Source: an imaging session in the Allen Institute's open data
# As a mouse rests, one neuron's synapses fall into step and follow a movie less faithfully

A neuron in this mouse's visual cortex showed about the same average glutamate signal, at the synapses that could be seen, whether the animal was sprinting or had sat still for several minutes. What changed was the timing. During running, the synapses were nearly independent of one another. Over minutes of rest they began to rise and fall together in slow waves that spanned the dendritic tree. They also followed a movie less than half as well, through a change in either the brain or the eye. The cell fired in both conditions, but at rest its firing came with a much larger surge of shared input.

This is one cell in one mouse. The animal happened to alternate bouts of running with five rests of four to nine minutes, which makes the change unusually easy to follow.

## The cell and the experiment

A pyramidal neuron in layer 2/3 of primary visual cortex collects thousands of excitatory synapses. Its basal dendrites, around the cell body or soma, are thought to receive mostly local and feedforward input. Its apical dendrites climb towards the surface, where feedback from other areas also arrives.

This neuron, presumably pyramidal, lay 174 µm deep in a 16-week-old wild-type male. It carried a green sensor, iGluSnFR4f, which flashes when glutamate lands on the membrane, and a red calcium sensor, RCaMP3, which reports the cell's own firing. A SLAP2 two-photon microscope followed both, 100 to 200 times a second, for 65 minutes. Signals are given as fractional changes in brightness (ΔF/F).

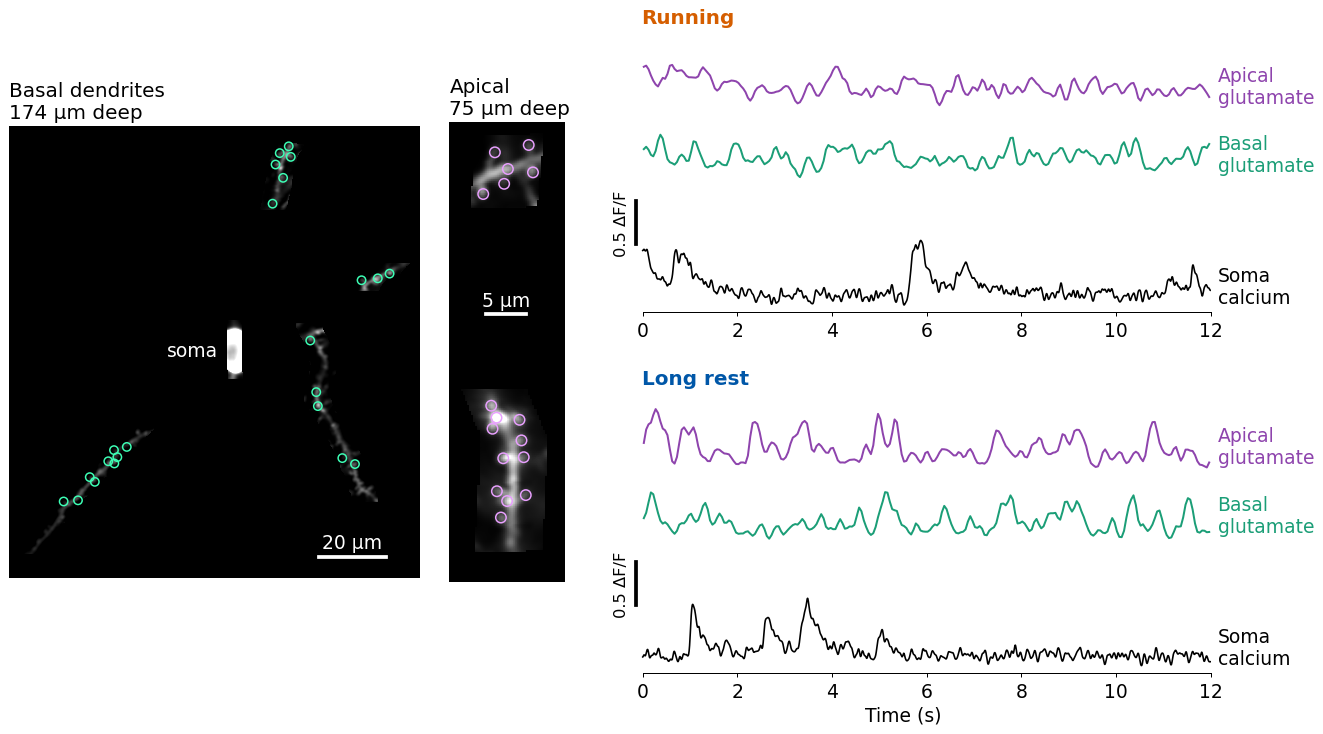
Circles mark the 40 input sites, each probably one synapse or a few close neighbours. Twenty-three lay on four basal branches and 17 on two apical branches about 100 µm higher. The traces show the average input to each group, and the soma's calcium, in two stretches of typical synchrony. Over the session the soma produced 1,243 calcium events, or 0.32 per second. Each probably marks a spike or a burst, and many single spikes were likely missed.

The mouse was head-fixed on a wheel and had no task. It watched drifting gratings (eight directions, 20 times each) and five showings each of natural film clips, scrambled versions of them, and "zebra noise", a movie of shifting black and white stripes. Well-tuned sites reached half their response about 90 ms after a grating appeared, so stimulus and recording were in register.

The mouse ran for 34% of the session, mostly in the first half. "Brief rest" means stillness within a minute of running (19%), and "long rest" means stillness more than two minutes after it (32%, none in the first 20 minutes). No pupil or eye measurements were available, so arousal is inferred from the wheel.

## Rest changes the timing of input more than its amount

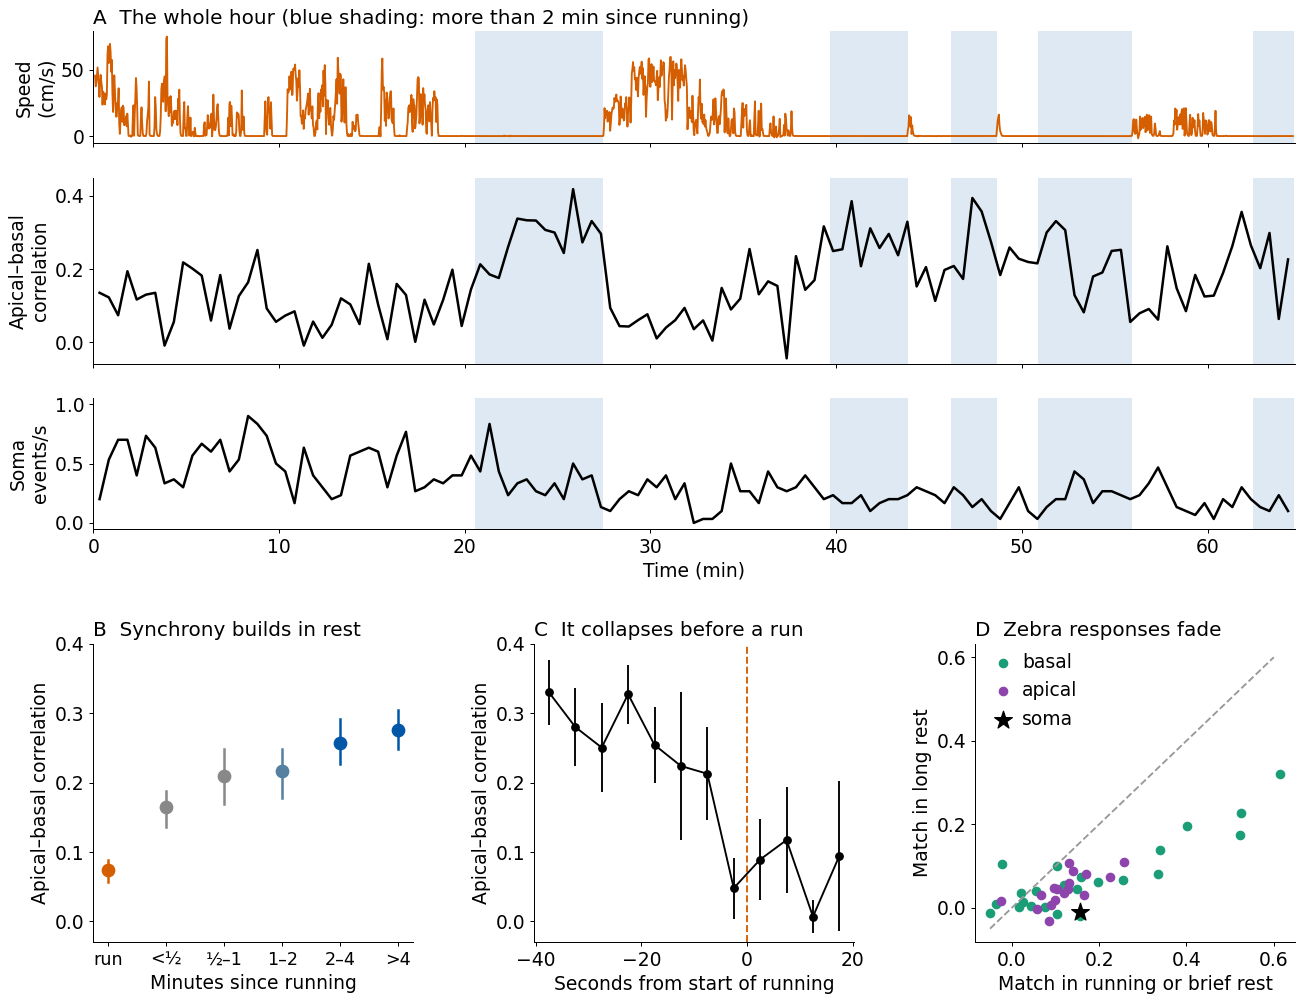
Average glutamate differed by no more than 5% among the three states, although that average includes noise, which would mute a real change. Synchrony changed more than threefold (A, B). The correlation between summed apical and summed basal input, taken in 50 ms steps, was 0.07 during running (95% interval 0.06 to 0.09), 0.18 in brief rest and 0.27 in long rest (0.24 to 0.29).

The shared signal of long rest was a slow, irregular swell. About 80% of it lay at or below 2 Hz, and the two ends of the tree stayed correlated over a span of roughly 220 ms, with neither leading. Thirty-nine of the 40 sites moved in the same direction. Yet each site remained mostly independent: the average pair correlated at just 0.026, against 0.008 during running. A faint common tendency becomes substantial when many synapses are added, and adding is what a neuron does.

The waves needed no stimulus. In the short gaps of plain grey between stimuli, the correlation was 0.08 during running and 0.34 in long rest. Sites that followed the crowd on grey also followed it during films (correlation across sites 0.94, or 0.90 allowing for their brightness). Visual responses thus seem to ride on a standing pattern of shared activity.

Movement is an unlikely cause, because synchrony was greatest when the mouse was stillest. Nor did running simply bury it in noise: the shared fluctuation itself, measured as covariance, was five times smaller. The difference persisted when the soma was silent, and among only the largest glutamate flashes. Glutamate drifting in from nearby synapses may still contribute.

Electrode recordings have shown that the voltage of visual cortical neurons swings slowly in quiet mice and steadies during locomotion (Bennett et al., 2013; Polack et al., 2013). This cell shows a likely source of such swings. The neurons that supply its apical and basal dendrites probably pass through active and quiet moments together.

## Synchrony builds over minutes and collapses in seconds

About half of the change came promptly when the mouse stopped: the correlation was 0.17 in the first half minute. It then crept up to 0.22 in the second minute and 0.28 beyond four minutes (B). The slow climb was clear in three of the five long rests. The other two rose early and showed no lasting climb.

The way back was abrupt (C). Across six starts that followed at least a minute of stillness, the correlation was 0.30 between 40 and 10 seconds before the run. It fell to 0.04 in the last five seconds, when the mouse was usually already fidgeting and the wheel averaged 0.5 cm/s. Fidgets that led to no run also came with half the usual resting synchrony. Once the mouse was running, speed mattered little: the correlation was 0.08 at a walk and 0.06 above 25 cm/s.

The inputs therefore seem to track arousal, or movement of any kind, more than speed. In other mice, cortical axons that release acetylcholine and noradrenaline become active before walking begins, and the acetylcholine signal fades slowly afterwards (Reimer et al., 2016). That would fit the asymmetry here, though neither transmitter was measured. The climb over minutes may be the animal growing drowsy.

## In long rest the synapses follow a movie poorly

Zebra noise was the most dependable movie, driving 36 of the 40 sites more repeatably than chance. During running and brief rest, a site's activity correlated from one showing to the next at 0.12 on average. Natural films reached 0.06 and scrambled films 0.02.

Stopping did no immediate harm. Zebra responses were equally repeatable in running and brief rest, although synchrony had already more than doubled. The loss came later. The last two showings each contained both long rest and more active periods, and can be compared with the average response to the first three (D). The match was 0.15 during running or brief rest and 0.06 in long rest, and it fell at 35 of the 40 sites. The soma's match fell from 0.16 to about zero.

Because both states occurred within the same showings, fading sensors or familiarity cannot readily explain this. The sites also fluctuated just as strongly overall. It was the part of their activity that reproduced the earlier response that shrank, by about 60%.

The response partly changed as well. A minute and a half of the movie was seen twice in long rest, and those two showings matched each other at 0.05. That is well below the 0.12 of active showings, but about three times what a merely weakened copy of the active response would give.

The cell was not blind. Its best-tuned sites kept a median 74% of their grating response in long rest, ranging from about half to one and a half times. One moment in a natural film drew a very large somatic event on each of the first three showings, once after seven minutes of stillness, although it failed on the last two.

A drowsy thalamus and cortex may pass on a weaker, altered version of the image. The serious alternative is the eye. A shifted gaze or a drooping lid would spoil or change responses to a detailed movie while partly sparing those to a full-screen grating, and this session cannot separate the two explanations.

## Firing comes with a surge of input, largest at rest

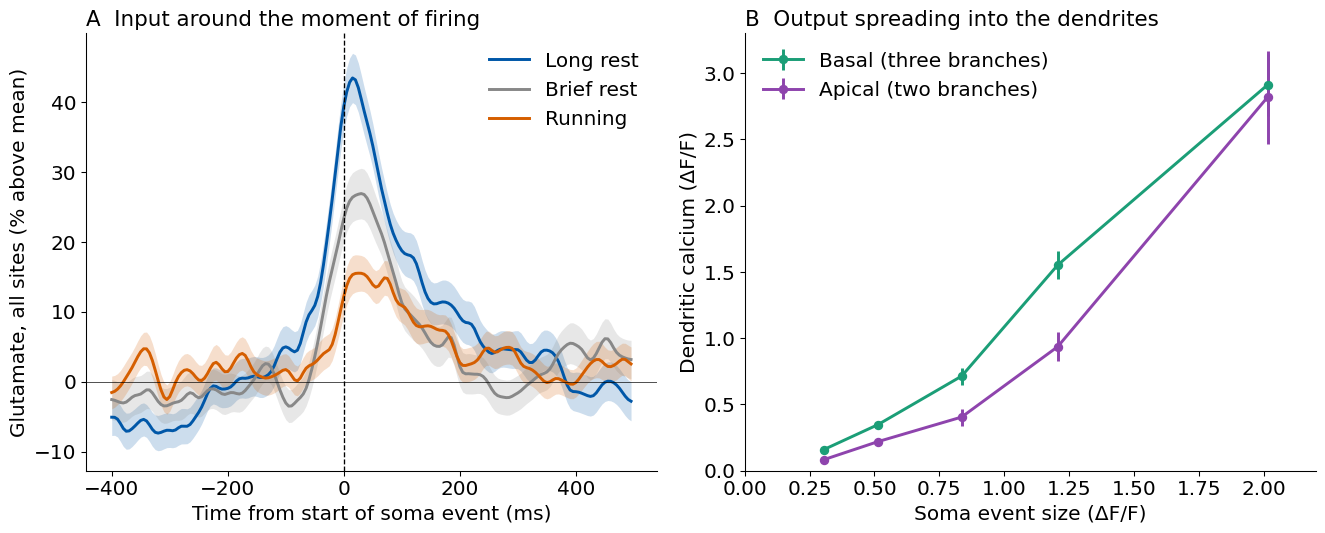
Somatic events coincided, on average, with a short surge of glutamate across the tree, about 120 ms wide (A, with standard errors). For 801 well-separated events, input was already 14% above its mean in the 50 ms before calcium began to rise. That head start argues against red light leaking into the green signal.

The surge depended on state. Just before the event it was 22% in long rest, 13% in brief rest and 5% during running, each uncertain by 2 to 3 points, and it peaked at about 43, 27 and 16%. The somatic events were of similar size, and the gap held in the middle of the session alone (25% against 6%).

Most of the surge was unrelated to the picture: at the same movie frames on other showings, input was only 1% above its mean. The picture may have counted for more outside long rest. When both showings fell in running or brief rest, about 3 points of a 9% rise recurred.

The surge was widely shared. Thirty-four sites tended to rise before firing, and 22 did so reliably, 12 apical and 10 basal. Sites that followed the other synapses most closely were the best heralds of firing (rank correlation 0.48). How faithfully a site followed zebra noise made no difference (0.02).

Forty sites are a tiny sample, and they predicted little. They distinguished a moment before firing from a quiet moment 58% of the time, where chance is 50%. Giving each its own weight did no better on held-out data than simply adding them.

A plausible reading is that network waves help lift the resting cell to threshold. The running cell need not fire in a different way. Shared fluctuations were less than half as large during running, which accounts for much of the smaller surge, and nearly independent sites say little about the thousands out of view.

Running did not make the cell fire more. Raw event rates were similar in running and stillness, but the mouse ran mostly early, when events were most frequent. Allowing for time and stimulus, they came about 1.5 times as often at rest.

## Small events reach the apical branches weakly

The cell's output also travelled back into its dendrites (B). Small somatic events, averaging 0.3 ΔF/F, raised calcium by 0.16 in basal branches and only 0.08 in apical ones. The 34 largest, averaging 2.0 and mostly early in the session, raised it by 2.9 and 2.8. A roughly sevenfold increase at the soma thus became an eighteenfold increase in the basal branches and a more than thirtyfold one in the apical branches. The growth was graded, with no sharp threshold.

Weak signals are undercounted in dim dendrites, which exaggerates both curves, and one basal branch was nearly as steep as the apical ones. Even so, the brightest apical site nearly tripled its response relative to the soma, while the brightest basal site gained nothing. The apical branches gave little sign of large events of their own. All 30 of the largest transients spanning both branches came with somatic activity, though this does not exclude more local events.

Layer 5 neurons behave similarly, probably because isolated spikes fade on their way up the dendrite while bursts get through (Francioni et al., 2019). If the large events here are bursts, the apical synapses receive strong news of only a small minority of the cell's output events. Those may be the moments when they can change strength, but that is a guess.

The shared calcium also ties five of the six branches to this soma. The sixth, a basal branch with nine sites, was too dim to check. Leaving it out changes neither the synchrony nor the surge.

## Running and rest favour different tuned inputs

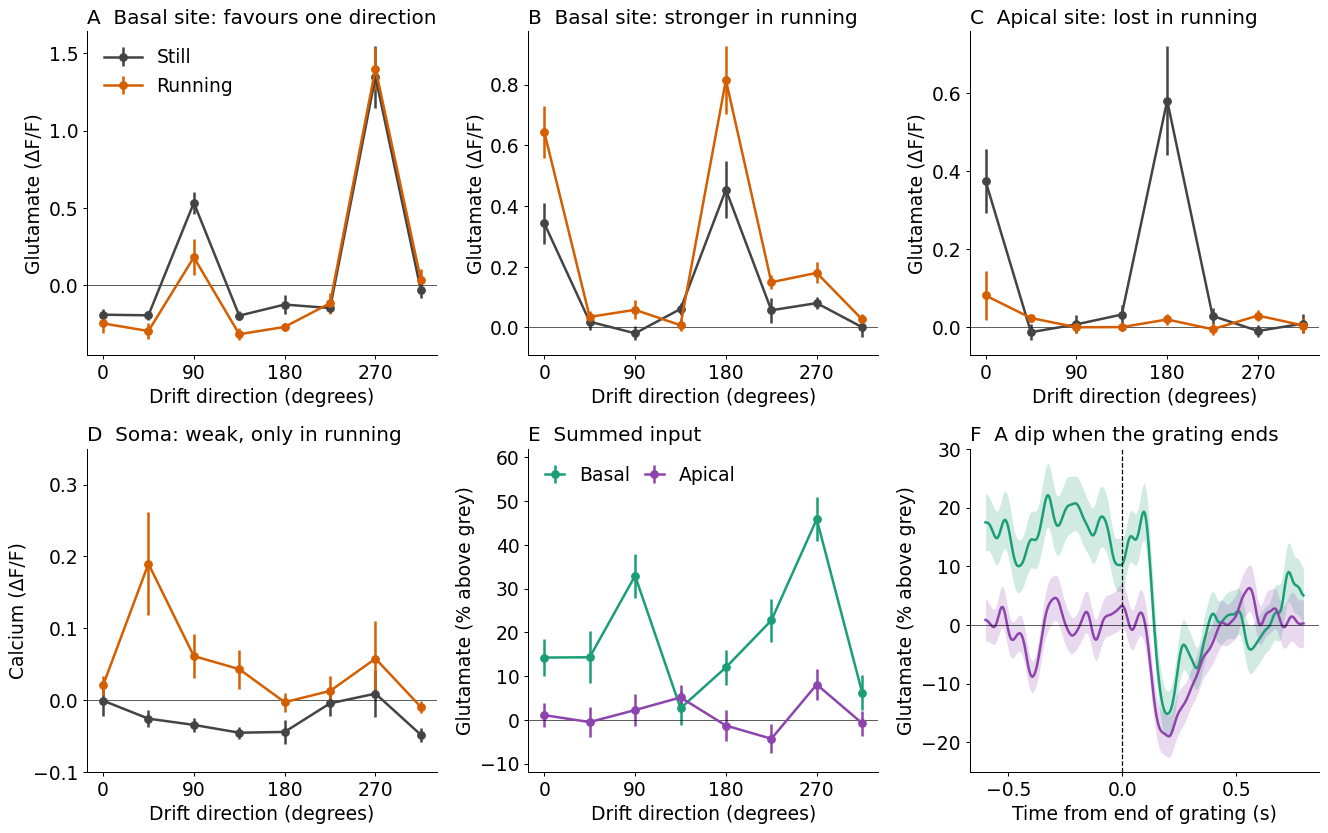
Grating direction mattered at 22 of the 40 sites, 14 basal and 8 apical. Eight sites stood out, with direction explaining 29 to 84% of their trial-to-trial variation (A to C show three). On held-out trials their preferred grating raised glutamate to a median 2.6 times its level on grey, while the perpendicular grating did almost nothing. Between them they preferred all four orientations tested. Such a mixture on one neuron is a familiar result.

Less expected was how differently they changed with state. Three basal sites responded 1.8 to 2.8 times as strongly in running as in stillness. Another, on the dim branch, responded half as much, and three sites showed no clear change. One apical site lost about 90% of its response (C), or about 75% leaving out the first 20 minutes, when the mouse mostly ran and the site never responded. Its baseline brightness was unchanged, so it had probably not moved out of focus.

A basal site with the same preferred orientation nearly doubled its response (B). But almost two thirds of still trials fell in long rest, and this site's difference was mostly a loss in that state: it responded nearly as well in shorter rests as in running. The other two enhanced sites were stronger in running than in either kind of rest.

Running is known to raise visual responses in this cortex on average, while also recruiting several kinds of inhibitory neuron (Pakan et al., 2016). The cells supplying these synapses may differ in which effect wins. The receiving neuron gets a different mixture of visual evidence as the animal's state changes.

Gratings raised summed basal input by 19% and apical input by 1% (E). This suits the idea of feedforward drive to basal dendrites, but six sites supplied three quarters of the basal rise, and site by site the two groups did not differ reliably. Four sites, three of them apical, were suppressed by 17 to 32%.

The soma answered gratings weakly, and only during running (D). Its event rate then rose from 0.08 per second on grey to 0.25, whereas in stillness it went from 0.29 to 0.18. These rates rest on only 110 events, but suggest that running mainly removed background firing. The soma's tentative preference, 45 degrees, was not the 270 degrees favoured by its summed basal input. Unseen synapses or inhibition presumably decided the matter.

## Tuned inputs last the hour while the soma's signal fades

The eight best-tuned sites adapted unevenly within a two-second grating. Four lost 23 to 35% of their response between the first and last half second, three held level and one grew. Across the hour they did not tire: responses in the second half were a median 99% of those in the first.

A more widespread effect came when a grating ended (F). Between 150 and 300 ms later, total glutamate fell 13% below its level on grey, and it recovered within about half a second. Thirty-two sites dipped, and blank trials produced no dip. Apical input fell by 16% even though the grating had barely raised it. Inhibition that briefly outlasts excitation in the surrounding network could explain this, and would mean that the steady apical total concealed a balance between the two.

The soma's signal ran down. Its event rate fell from 0.51 per second in the first quarter of the session to 0.20 in the last, and it fell during both running and brief rest. Average glutamate in those two quarters differed by about 1%, though it was 11% lower in the second quarter. Both sensors dimmed over the hour, the green by 17% and the soma's red by 19%.

The cell's firing probably fell less than these counts imply. A somatic event of a given size came with about twice as much dendritic calcium in the last quarter as in the first. That would be expected if each spike left a smaller mark at the soma, so that more were missed. The cell may also have become less excitable or more inhibited, perhaps through prolonged illumination.

## What this cell suggests

For this neuron, "not running" covered at least two conditions. In the first minute of rest its inputs were partly synchronised but still followed zebra noise as well as ever. A few minutes later they were more synchronised and much less faithful to the movie, and the cell's firing came with the largest surges shared across the tree. The average glutamate signal revealed almost none of this. Whether the late condition reflects a drowsy cortex, a drowsy eye or both would take a recording that includes the pupil.

